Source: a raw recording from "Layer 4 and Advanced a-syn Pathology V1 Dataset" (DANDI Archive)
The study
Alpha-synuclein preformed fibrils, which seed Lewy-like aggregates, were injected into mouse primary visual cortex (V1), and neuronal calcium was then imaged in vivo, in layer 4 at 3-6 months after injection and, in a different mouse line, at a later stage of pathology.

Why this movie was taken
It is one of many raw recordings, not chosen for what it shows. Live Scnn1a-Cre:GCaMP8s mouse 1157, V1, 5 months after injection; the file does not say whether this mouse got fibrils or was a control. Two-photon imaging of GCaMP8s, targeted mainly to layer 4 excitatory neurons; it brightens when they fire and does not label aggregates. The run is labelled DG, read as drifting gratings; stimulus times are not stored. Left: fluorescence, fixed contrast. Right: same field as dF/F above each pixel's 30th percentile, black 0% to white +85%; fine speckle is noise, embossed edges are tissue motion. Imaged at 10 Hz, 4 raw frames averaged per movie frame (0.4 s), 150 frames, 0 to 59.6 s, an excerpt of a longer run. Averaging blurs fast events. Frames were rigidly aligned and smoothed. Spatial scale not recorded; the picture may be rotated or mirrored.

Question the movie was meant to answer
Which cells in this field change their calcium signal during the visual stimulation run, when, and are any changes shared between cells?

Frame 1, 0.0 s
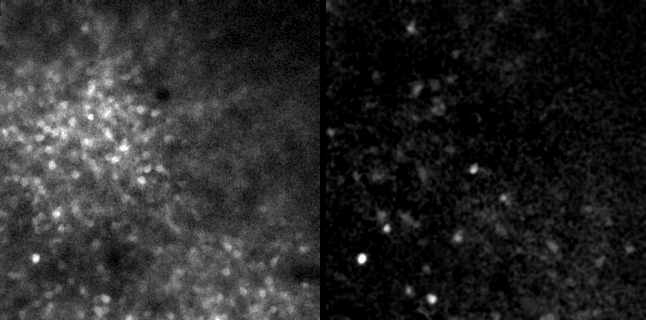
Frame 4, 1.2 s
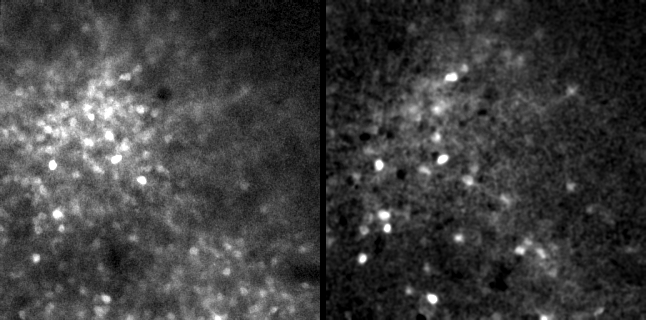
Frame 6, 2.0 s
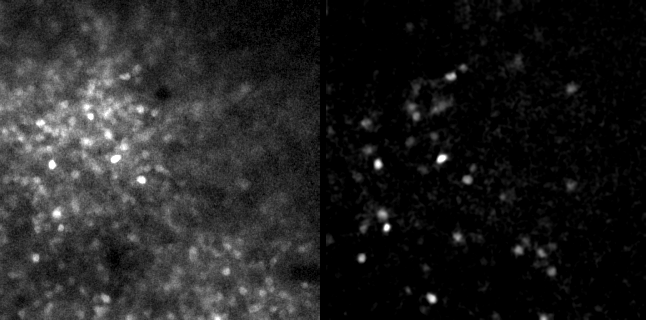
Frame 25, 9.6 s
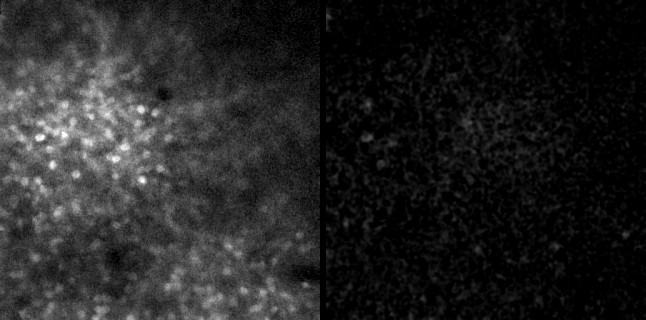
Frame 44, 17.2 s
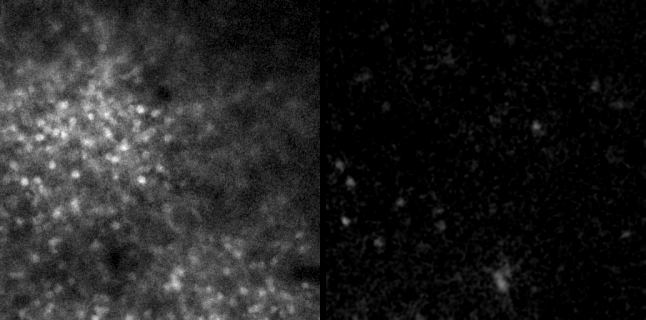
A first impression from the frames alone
Cells dip to or below baseline during the first shared burst, apparently the same cells that fire strongly later. Seen in frames: at 1.2-1.6 s, while the field brightens and other somata fire, a few round, soma-sized spots turn black in dF/F. The notes do not describe them. At contact-sheet resolution, the three dense-group spots match the low soma active at 18-24 and 55-59 s, a deeper outer-side soma that peaks near 36 s, and the lowest of three stacked outer-side cells. A dark patch at 1.2 s in the looser group overlies the cluster that flares at 17-21 s. Established knowledge: some V1 neurons fall below spontaneous activity during non-preferred stimuli. Inference: the first event may be bidirectional, suppressing tonically active cells that prefer another stimulus while it recruits its own set. The main rival is axial movement, because sharply focused bright cells lose most signal when displaced and are also the cells with the clearest transients.

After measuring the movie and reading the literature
Already-quiet cells only look newly dark
A few brain cells look black while their neighbours flash, but nearly all were already dim before the flash and stand out mainly because the background lit up around them and the display draws everything below baseline as black.

The decisive test of the suppression idea, whether the dips recur with one grating in the full 10 Hz run, could not be done: neither stimulus times nor raw frames are available here. Axial movement could only be judged indirectly.

The black, soma-sized spots at 1.2-1.6 s are real in the display. The first reader largely matched them to later-active cells: the low outer one fires near 18-22 s and after 55 s, the deeper one near 36 s, and the patch overlies a cluster that flares near 18 s.

They do not, as a group, dip with the burst. In linearised fluorescence six of seven sampled spots are already about 10% below baseline in frames 1-3 and brighten slightly in frames 4-5, less than the tissue around them. Of 172 somata, eight are below baseline at frame 4, and all eight were so beforehand. Zero or one, depending on the reference window, shows a corrected drop beyond 10%, within the null. The same test found 40 of 40 injected 15% dips but only 23 of 40 at 10%.

The display explains the look. Everything at or below baseline is black, so quiet cells are invisible on a dark field and become holes on a grey one. Adding only the burst's smooth background to frames 1-3, 6-8 and 10-14 turned four, five and five of seven named spots into holes where none was recorded; control frames 60-64 gave none. The 0.4 s averaging did not create this, but could hide brief dips. Starting the excerpt here may matter to the long low phase, which is unusual for the clip (16 of 172 cells) and whose cause, quiet firing or slow drift, is untested.

Some measurements go the other way. One patch point, (179,271), falls from -.01 to -.05. Three dense-group cells show corrected falls of .05-.07 at frame 5, inside their usual range. At frames 6-8, 12 of 172 cells are over 10% lower (null median 5, 95th percentile 23), and (64,135) is unusually low for itself. Weak suppression stays possible at about 6%.

Lateral shifts are under 0.4 px, sharpness does not fall, and focus does not predict the step. In five other movies, 297 of 301 below-baseline somata at 20 field jumps were already low.

The record does not mention such cells and no paper was found. The nearest opened work, FISSA, describes background contamination and negative transients from subtraction. Nothing biological is left as new.

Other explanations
1. True suppression of cells preferring another stimulus, about 7%. For: cells are active later; (179,271) falls at the burst; (64,135) is unusually low after it. Against: 8 of 8 low cells were low beforehand, 6 of 7 spots brighten, the population count is within its null, and at six other field jumps the sampled cells mostly rise. Dips below about 10%, or fast ones blurred by 0.4 s averaging, are not excluded.

2. Motion at the burst as the main cause, about 4%. Against: residual lateral shifts below 0.4 px, sharpness 1.10 x median, no crescents seen, no dependence on focus (r = -.02) and equally bright neighbours rise. Axial position was not measured, only proxied; frame 4 has the lowest correlation with the mean image (.87). Slow axial drift could explain the long low phase.

3. Clipping or over-subtraction. Left-panel clipping touches the peaks of the first three cells (17-41% of core samples), not their low values. Heavier neuropil weights enlarge apparent falls (0.4 to 1.0: steps of +.02 to -.07), so small corrected declines depend on the weight.

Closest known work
Nearest opened: PMC5823956 (FISSA, passages read). Same: background contaminates somatic signals, and subtraction gives negative transients when the surround dominates. Differs: here the apparent dip comes from a zero-floored display beside a brightening field. Nothing biological is left as new.

PMC6971207 (passages read). Same: mouse V1 layer 4 calcium imaging, including Scnn1a-Cre mice, with reduced and slightly negative mean responses to familiar gratings. Differs: plasticity across days, known stimuli.

PMC8643497 (passages read). Same: two-photon imaging after fibril injection with neuropil correction. Differs: somatosensory layer 2/3, increased activity.

PMC8815790 (not opened; abstract opening). Background contamination causing false transients.

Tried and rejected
Could not be run: raw 10 Hz traces, the full run, recurrence with a given grating, and axial position. Run, with no support for suppression beyond null: step test on 172 somata with an all-frames null, two reference windows; neuropil weights 0, 0.4, 0.7, 1.0 (at 1.0, 18 of 172 below -.05 against a median of 15); injected dips; sharpness and brightness dependence; shifts and crescents; six other field jumps; five other movies; adding the burst background to other frames.

